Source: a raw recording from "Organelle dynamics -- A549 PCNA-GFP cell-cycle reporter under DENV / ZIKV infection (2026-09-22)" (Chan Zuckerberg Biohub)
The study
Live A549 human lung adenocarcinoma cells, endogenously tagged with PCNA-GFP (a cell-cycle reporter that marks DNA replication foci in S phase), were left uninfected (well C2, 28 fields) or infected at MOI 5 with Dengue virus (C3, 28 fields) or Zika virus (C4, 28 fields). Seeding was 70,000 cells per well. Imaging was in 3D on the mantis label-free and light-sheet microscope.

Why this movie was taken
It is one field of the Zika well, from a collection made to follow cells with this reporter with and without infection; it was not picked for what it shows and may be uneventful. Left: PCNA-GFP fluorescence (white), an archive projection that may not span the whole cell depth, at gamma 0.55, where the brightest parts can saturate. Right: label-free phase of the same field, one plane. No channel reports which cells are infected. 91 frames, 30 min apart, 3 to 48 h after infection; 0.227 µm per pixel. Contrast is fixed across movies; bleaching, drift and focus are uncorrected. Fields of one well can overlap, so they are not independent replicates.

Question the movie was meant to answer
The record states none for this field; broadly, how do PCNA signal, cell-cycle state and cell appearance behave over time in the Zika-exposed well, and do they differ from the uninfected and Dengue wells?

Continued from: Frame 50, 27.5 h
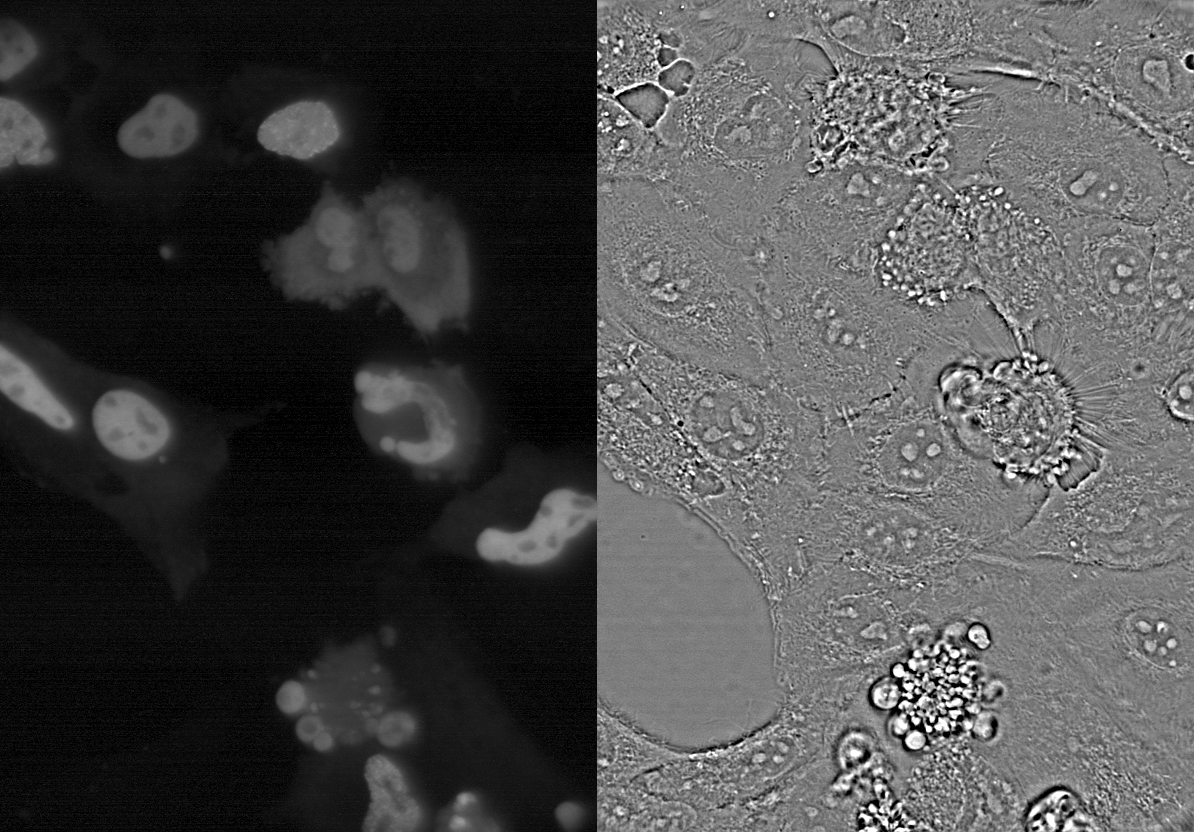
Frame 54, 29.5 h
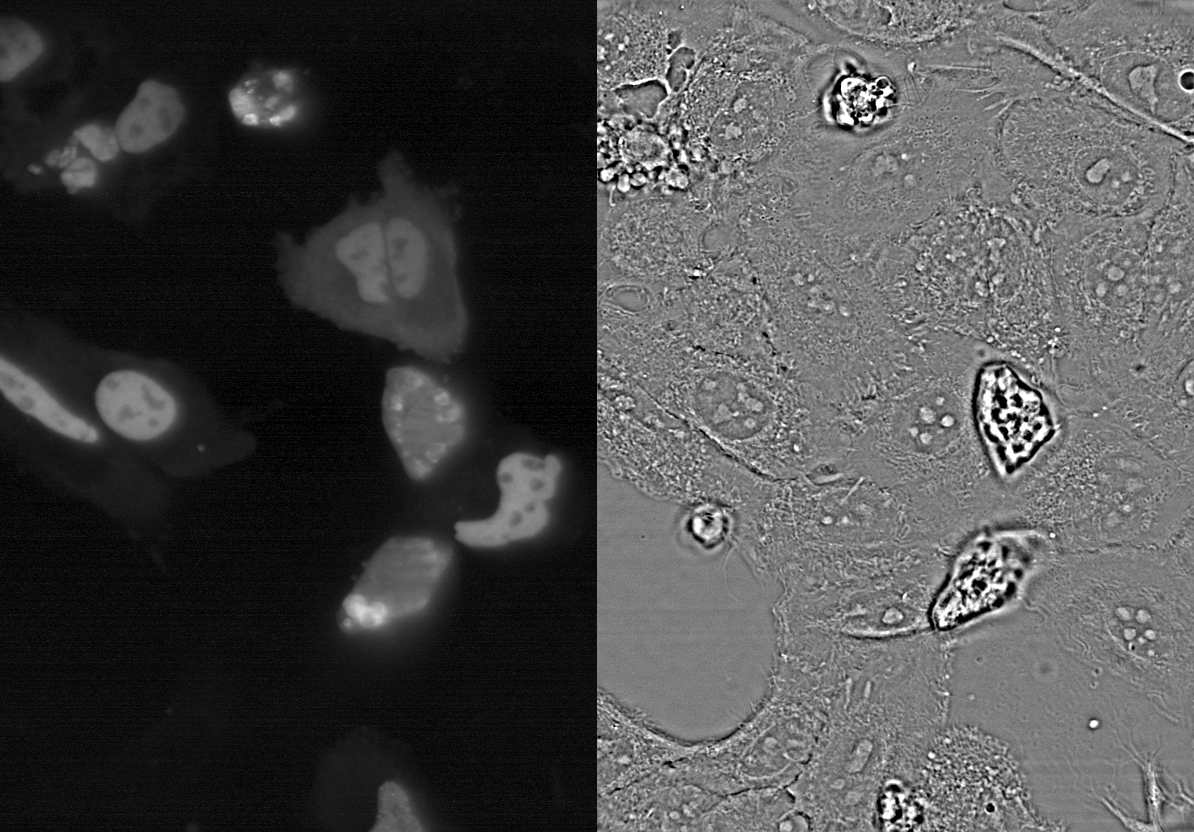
Apoptosis-like death spreads, striking labelled cells in different cycle stages. The adjacent pair's upper partner held only faint replication spots at 27.5 h; by 28.0 h its body has collapsed and PCNA lies in clumps, so it dies as S ends, about 17 h after its first foci, although its sister divided. The large cell's second daughter loses its curled nucleus in the same half hour, releasing PCNA among blebs. Both large-cell daughters then shrink from blebbing bodies into compact, angular remnants by 29.5 h, probably as water leaves and attachments fail; their brightening may be concentration rather than new PCNA.

At the left edge, the leftmost daughter, which entered S at 12.5 h and whose foci had faded since about 26 h, puts out a nuclear lobe and then breaks into pieces between 29.0 and 29.5 h as its cell blebs. It too fails late in S or just after, without dividing.

Growth continues alongside: the recent daughters lie flat, with nuclei importing PCNA, and a PCNA-dark cell rounds at 29.0 h and flattens by 29.5 h, probably having divided. Death is therefore selective. Uneven infection could explain this, as could light damage concentrated in labelled cells.

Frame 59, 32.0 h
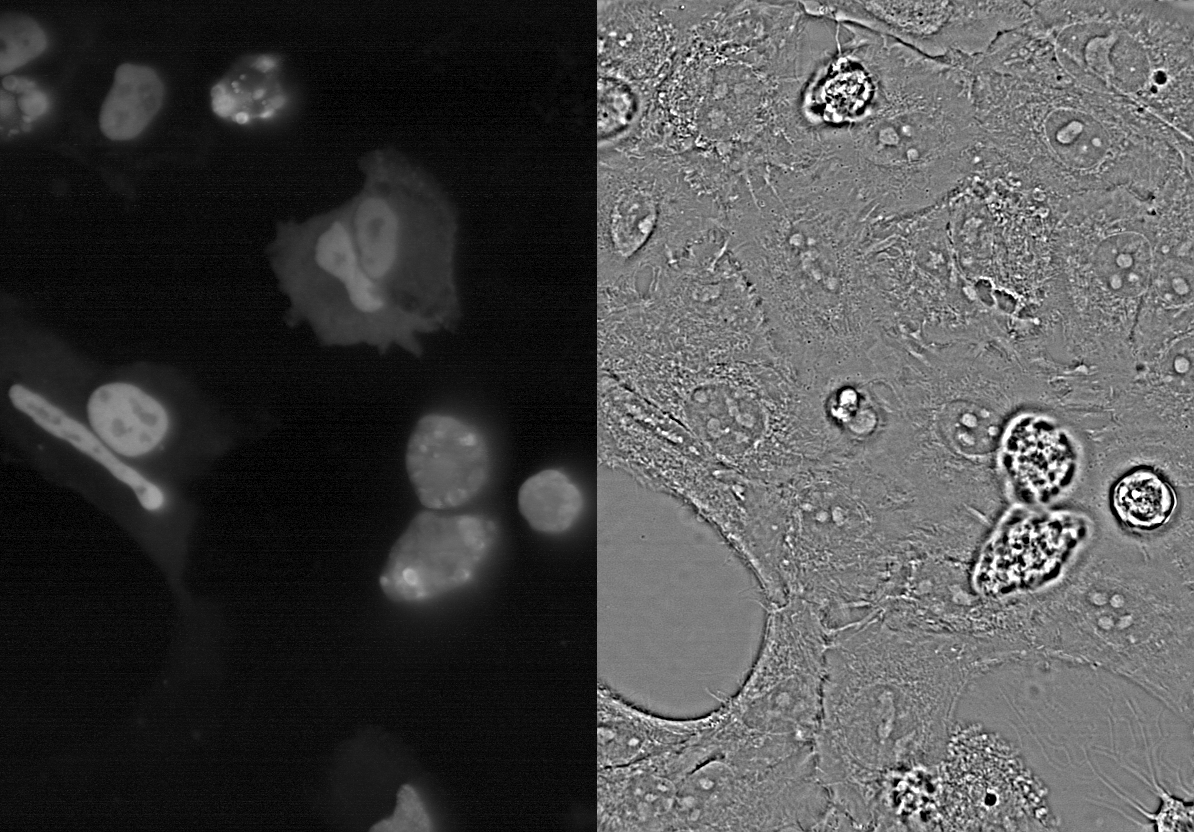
Death now takes another labelled cell, and this one shows no active replication. Its curved nucleus still holds smooth PCNA around clear nucleoli at 30.0 h. By 30.5 h the cell has contracted into a cluster of blebs with PCNA spread through it, so nucleus and cortex fail within one frame. It compacts by 31.0 h and separates as a sphere by 32.0 h, probably as its last adhesions fail. Together with the earlier deaths at or near the end of S, this argues against one vulnerable cycle stage.

The large cell's daughters change from angular to rounder remnants, probably as remaining anchorage is lost or water re-enters. They retain PCNA, so their membranes have probably not fully ruptured.

The recent daughters remain flat, but their nuclei now overlap and the border between them is unclear; one daughter lying over the other or incomplete separation could explain this. PCNA-excluding, vacuole-like gaps appear beside them at 32.0 h. Zika-infected neural progenitors form cytoplasmic vacuoles (PMC7697661), but one frame cannot establish that here. Most PCNA-dark neighbours stay spread, so death remains selective.

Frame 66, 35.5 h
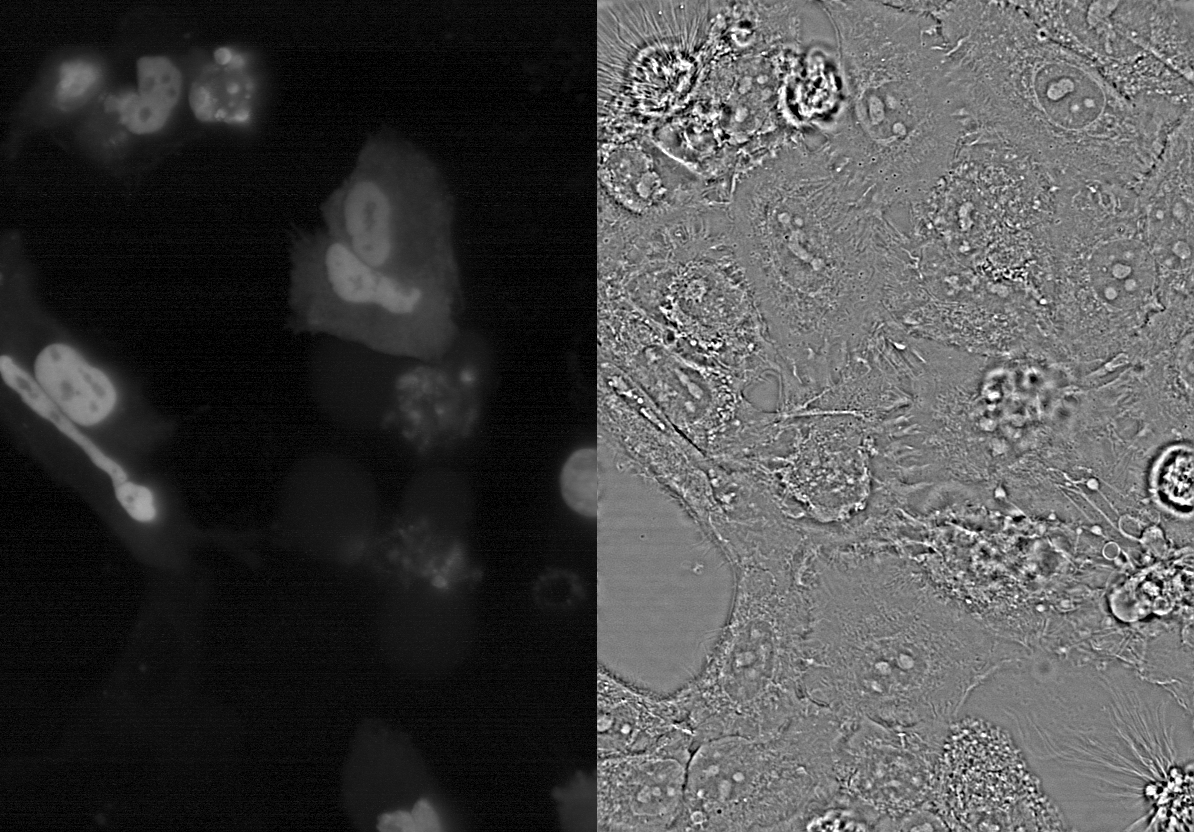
The dead cells now move from apoptosis-like shrinkage to rupture. The large cell's two remnants hold their PCNA until 33.0 h; by 33.5 h most is gone, phase contrast has collapsed, and faint, smooth PCNA-filled balloons swell beside speckled residues. This fits secondary necrosis about 5.5 to 6.5 h after collapse: soluble PCNA leaks or is diluted, while the remaining clumps may be trapped on condensed chromatin. In other work, caspase-3-cleaved gasdermin E drives this step (PMC5216131). The separated sphere remains PCNA-filled, so remnants rupture at different times.

At the upper left, one smooth nucleus keeps its nucleoli while PCNA-bearing fragments of two dead neighbours press against it, so its own cell still lives. A labelled cell beyond it rounds on dense fibres at 35.5 h, but its PCNA stays in a small, bright nucleus. That argues against mitosis and suggests a death without blebs. A cell without clear nuclear PCNA becomes a blebbed, refractile body at the right edge from 34.5 h; if it is dying, damage confined to labelled cells is less likely.

The recent daughters' gaps close by 34.0 h, which argues against lasting vacuolation. The long smooth nucleus develops a bulbous end behind a narrow neck, probably through uneven confinement or envelope weakness.

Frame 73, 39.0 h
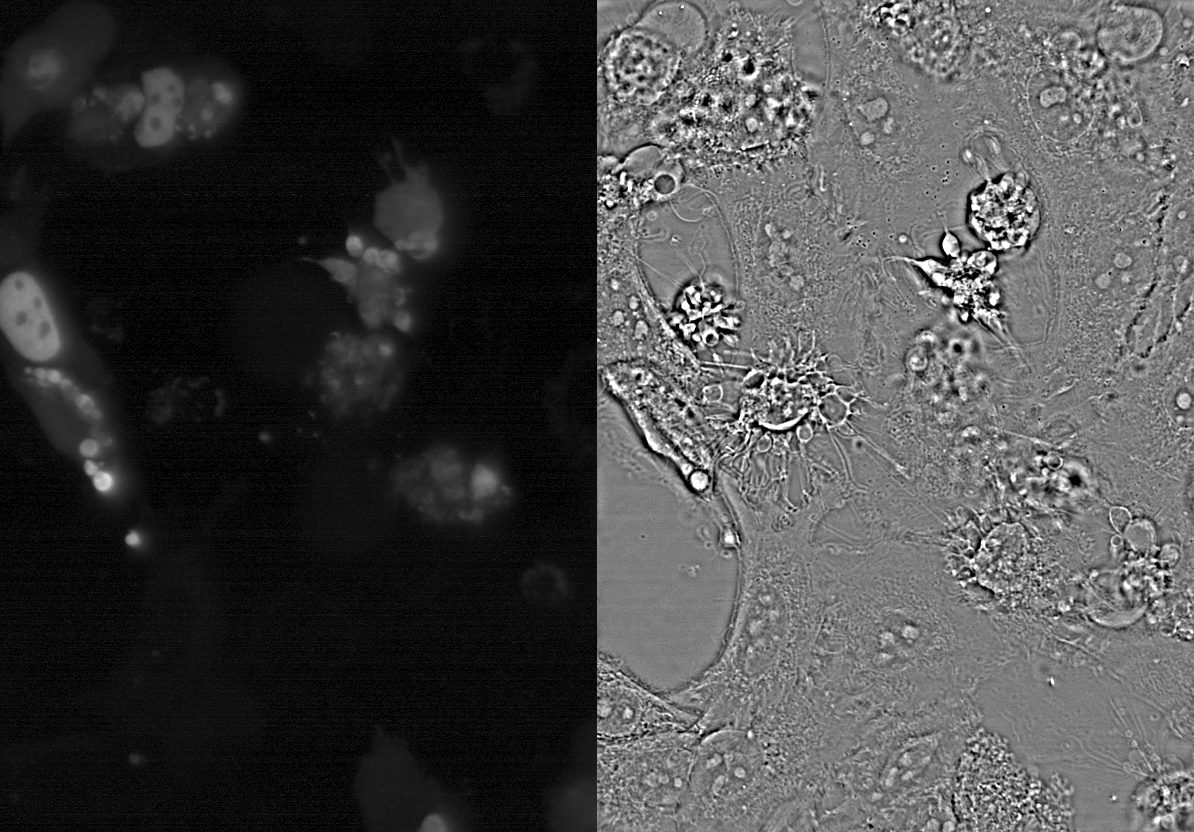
Apoptosis-like death now sweeps through much of the field, including PCNA-dark cells. The two recent daughters are still flat, with intact nuclei, at 37.0 h; one blebs by 37.5 h and the other by 38.0 h, with PCNA dispersed. They die half an hour apart, about 11 to 11.5 h after mitosis. That two bodies form favours overlapping cells over failed separation.

The long smooth nucleus breaks down more gradually: its neck thins at 36.5 h, it fragments at 37.0 h, and by 37.5 h PCNA lies in beads while the cell blebs. It showed no replication foci in about 34 h since its birth. The adjacent oval nucleus stays smooth and intact.

One PCNA-dark cell becomes a blebbed ball by 37.5 h, and another shrinks onto radiating, blebbed fibres by 39.0 h, probably dying. This weakens the idea of light damage confined to labelled cells and fits spreading virus-induced death, though infection remains unproven.

At the upper left, the cell that rounded at 35.5 h never blebs; by 38.5 h its condensed nucleus dims as PCNA fills a swollen body, suggesting a more lytic death. The lobed nucleus beside the old fragments persists with nucleoli.

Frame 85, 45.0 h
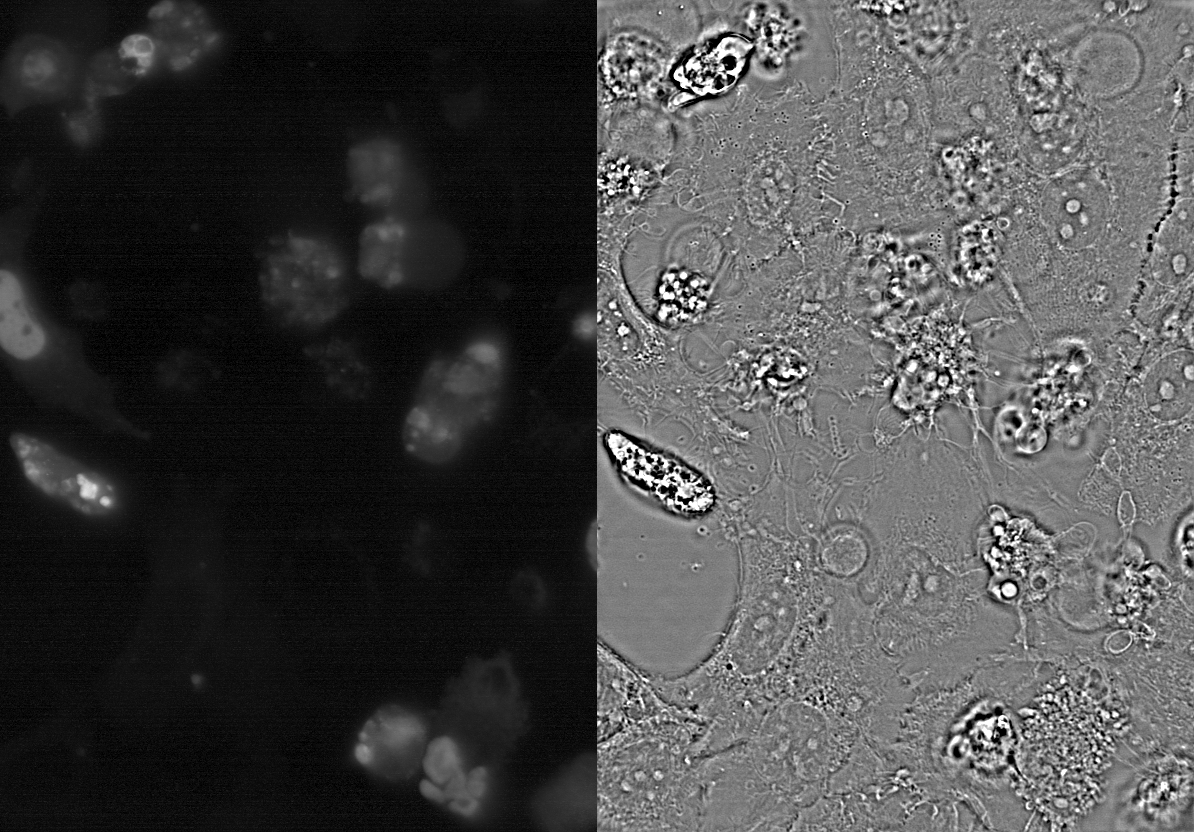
Death keeps claiming cells, labelled and PCNA-dark, yet division has not stopped. The last daughters' bodies lose their blebs by 40.0 h and round up by 41.0 h; between 41.5 and 42.0 h they lose phase contrast, and a faint, smooth PCNA balloon swells beside the residues. They thus reach probable secondary necrosis about 4 h after collapse, sooner than the large cell's daughters. The bead-filled body stays compact and keeps its PCNA through 45.0 h, so rupture is not on a fixed clock.

The upper-left lobed nucleus is intact at 40.5 h, but its cell collapses by 41.0 h, having shown no replication foci in some 37 h of life. A labelled cell at the lower edge blebs at 41.5 h and rounds into a clump-filled body. The PCNA-dark cell on blebbed fibres becomes a compact remnant by 40.0 h, confirming death; another collapses by 43.0 h.

In contrast, a PCNA-dark cell forms two joined bodies on retraction fibres at 44.0 h, each with a probable chromosome bar, and flattens by 44.5 h. The oval-nucleus cell survives and extends a process. No intact labelled nucleus shows clear replication foci.

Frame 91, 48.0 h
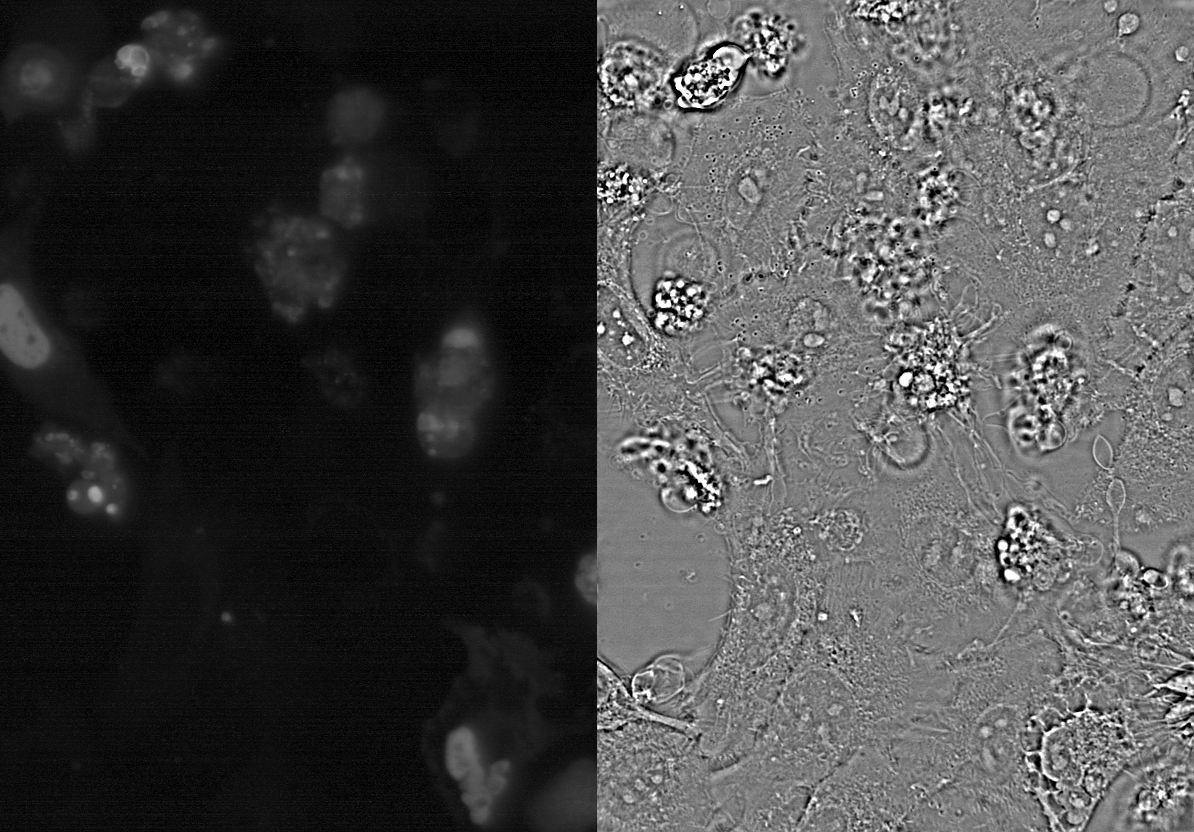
Delayed membrane failure reaches the bead-filled body. It stays compact and refractile through 45.5 h, then by 46.0 h loses its phase contrast and swells, leaving dimmer PCNA in balloons and bright residual clumps. This fits secondary necrosis about 8.5 h after collapse, slower than the earlier remnants; soluble PCNA probably leaks while a trapped fraction stays behind. The upper-left remnant is still compact and labelled.

Near the lower edge, a blebbed PCNA-positive body, already dead, shifts around its neighbour and leaves view by 47.5 h. That neighbour then pulls in its margin, leaving a scalloped border while smooth PCNA stays in a multilobed nucleus; early death is possible but unproven.

A PCNA-dark cell rounds on radiating fibres at 46.5 h and respreads by 47.0 h, probably a rapid mitosis, though its two daughters are not clearly resolved. The oval-nucleus cell survives with smooth PCNA, about 44 h after its birth. Death thus remains selective at 48 h. Two uninfected fields imaged the same way show no such wave, which makes light damage alone unlikely, but without an infection marker Zika's role in each cell is unproven.

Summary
PCNA loads onto DNA as replication foci in S phase, fills the nucleoplasm in G1 and G2, and disperses at mitosis or nuclear breakdown. Until about 26.5 h these A549 cells mostly cycle. Four divisions finish by 5 h, and labelled daughters begin entering S from 8 h. The large cell completes S by about 10.5 h and divides at 12.0 to 12.5 h. Another cell, born around 4 h, replicates from 8 to 24 h, about 16 h, and divides at 26.0 to 26.5 h. Coarse foci mark both the opening and the end of S, with finer foci and a bright nuclear rim between.

At 27.0 h apoptosis-like death becomes clear, after one nucleus had wrinkled and shrunk for about 2 h. Cells contract and bleb, and nuclei fail, usually within one or two frames. Death takes the large cell's daughters, two cells at or near the end of S, focus-free cells and, later, PCNA-dark cells. Dead bodies compact, and several then swell and lose PCNA, consistent with secondary necrosis. One edge cell instead rounds without blebs and swells. By 48 h much of the field is dead or dying, yet flat survivors remain and a PCNA-dark cell still divided at about 44 h.

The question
Partly. Within this Zika-exposed field, PCNA resolves S phase and its exit (3.0, 11.5, 20.0 and 25.0 h) and mitosis (12.0 and 26.0 h), so exposure imposed no uniform cell-cycle block. Appearance changes from flat, spread cells to selective, then widespread death (27.0, 29.5, 38.0 and 48.0 h). Clear foci are absent from intact labelled nuclei late on, but few such nuclei remain, so this does not show arrest.

Set beside other fields, death is the difference. Two uninfected fields fill with flat, dividing cells, some with foci at 48 h, and accumulate no comparable dead bodies; a second Zika field and one Dengue field show blebbed, then ballooned bodies from about 24 to 28 h onward. S length does not clearly differ: two uninfected cells took about 12.5 and 18 h. This is a view of a few fields, not a count, with one well per condition. Imaging light alone is an unlikely cause, since uninfected cells received it too, but without an infection marker a cell's death cannot be tied to its own infection.

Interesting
1. Only some sisters die together. The large cell's daughters collapse within about an hour near 27 to 28 h, and the later pair at 37.5 and 38 h. Three other pairs diverge: one cell divided while its sister died as S ended; one pair died at 29.5 and 37.5 h; in another one died at 41 h and one survived. Shared virus load could set timing in recently born pairs and drift later. The pattern is clear, the cause a guess, and five pairs are few. Compare sister and unrelated neighbour death times across fields with a viral reporter.

2. Three early daughters showed no replication foci for about 34, 37 and 44 h, the first two until death and the third, the oval-nucleus cell, to the end. Two were sisters. Uninfected cells also do this: one stayed focus-free from 3 to 48 h and another took about 38 h from division to S, so Zika is not needed. A549 cells can enter p21-dependent quiescence (PMC11876327). Tracking is fairly secure; the cause is a guess. Stain p21 and phospho-Rb after imaging in all wells and compare the focus-free fractions.

3. Collapse-to-rupture delay varied from about 4 to 8.5 h, with PCNA clumps remaining afterward. Gasdermin E, which drives secondary necrosis in other cells (PMC5216131), or anchorage might set the delay. The variation is fairly clear, the mechanism unknown. Test with caspase-3 and membrane-permeability dyes, with and without gasdermin E.

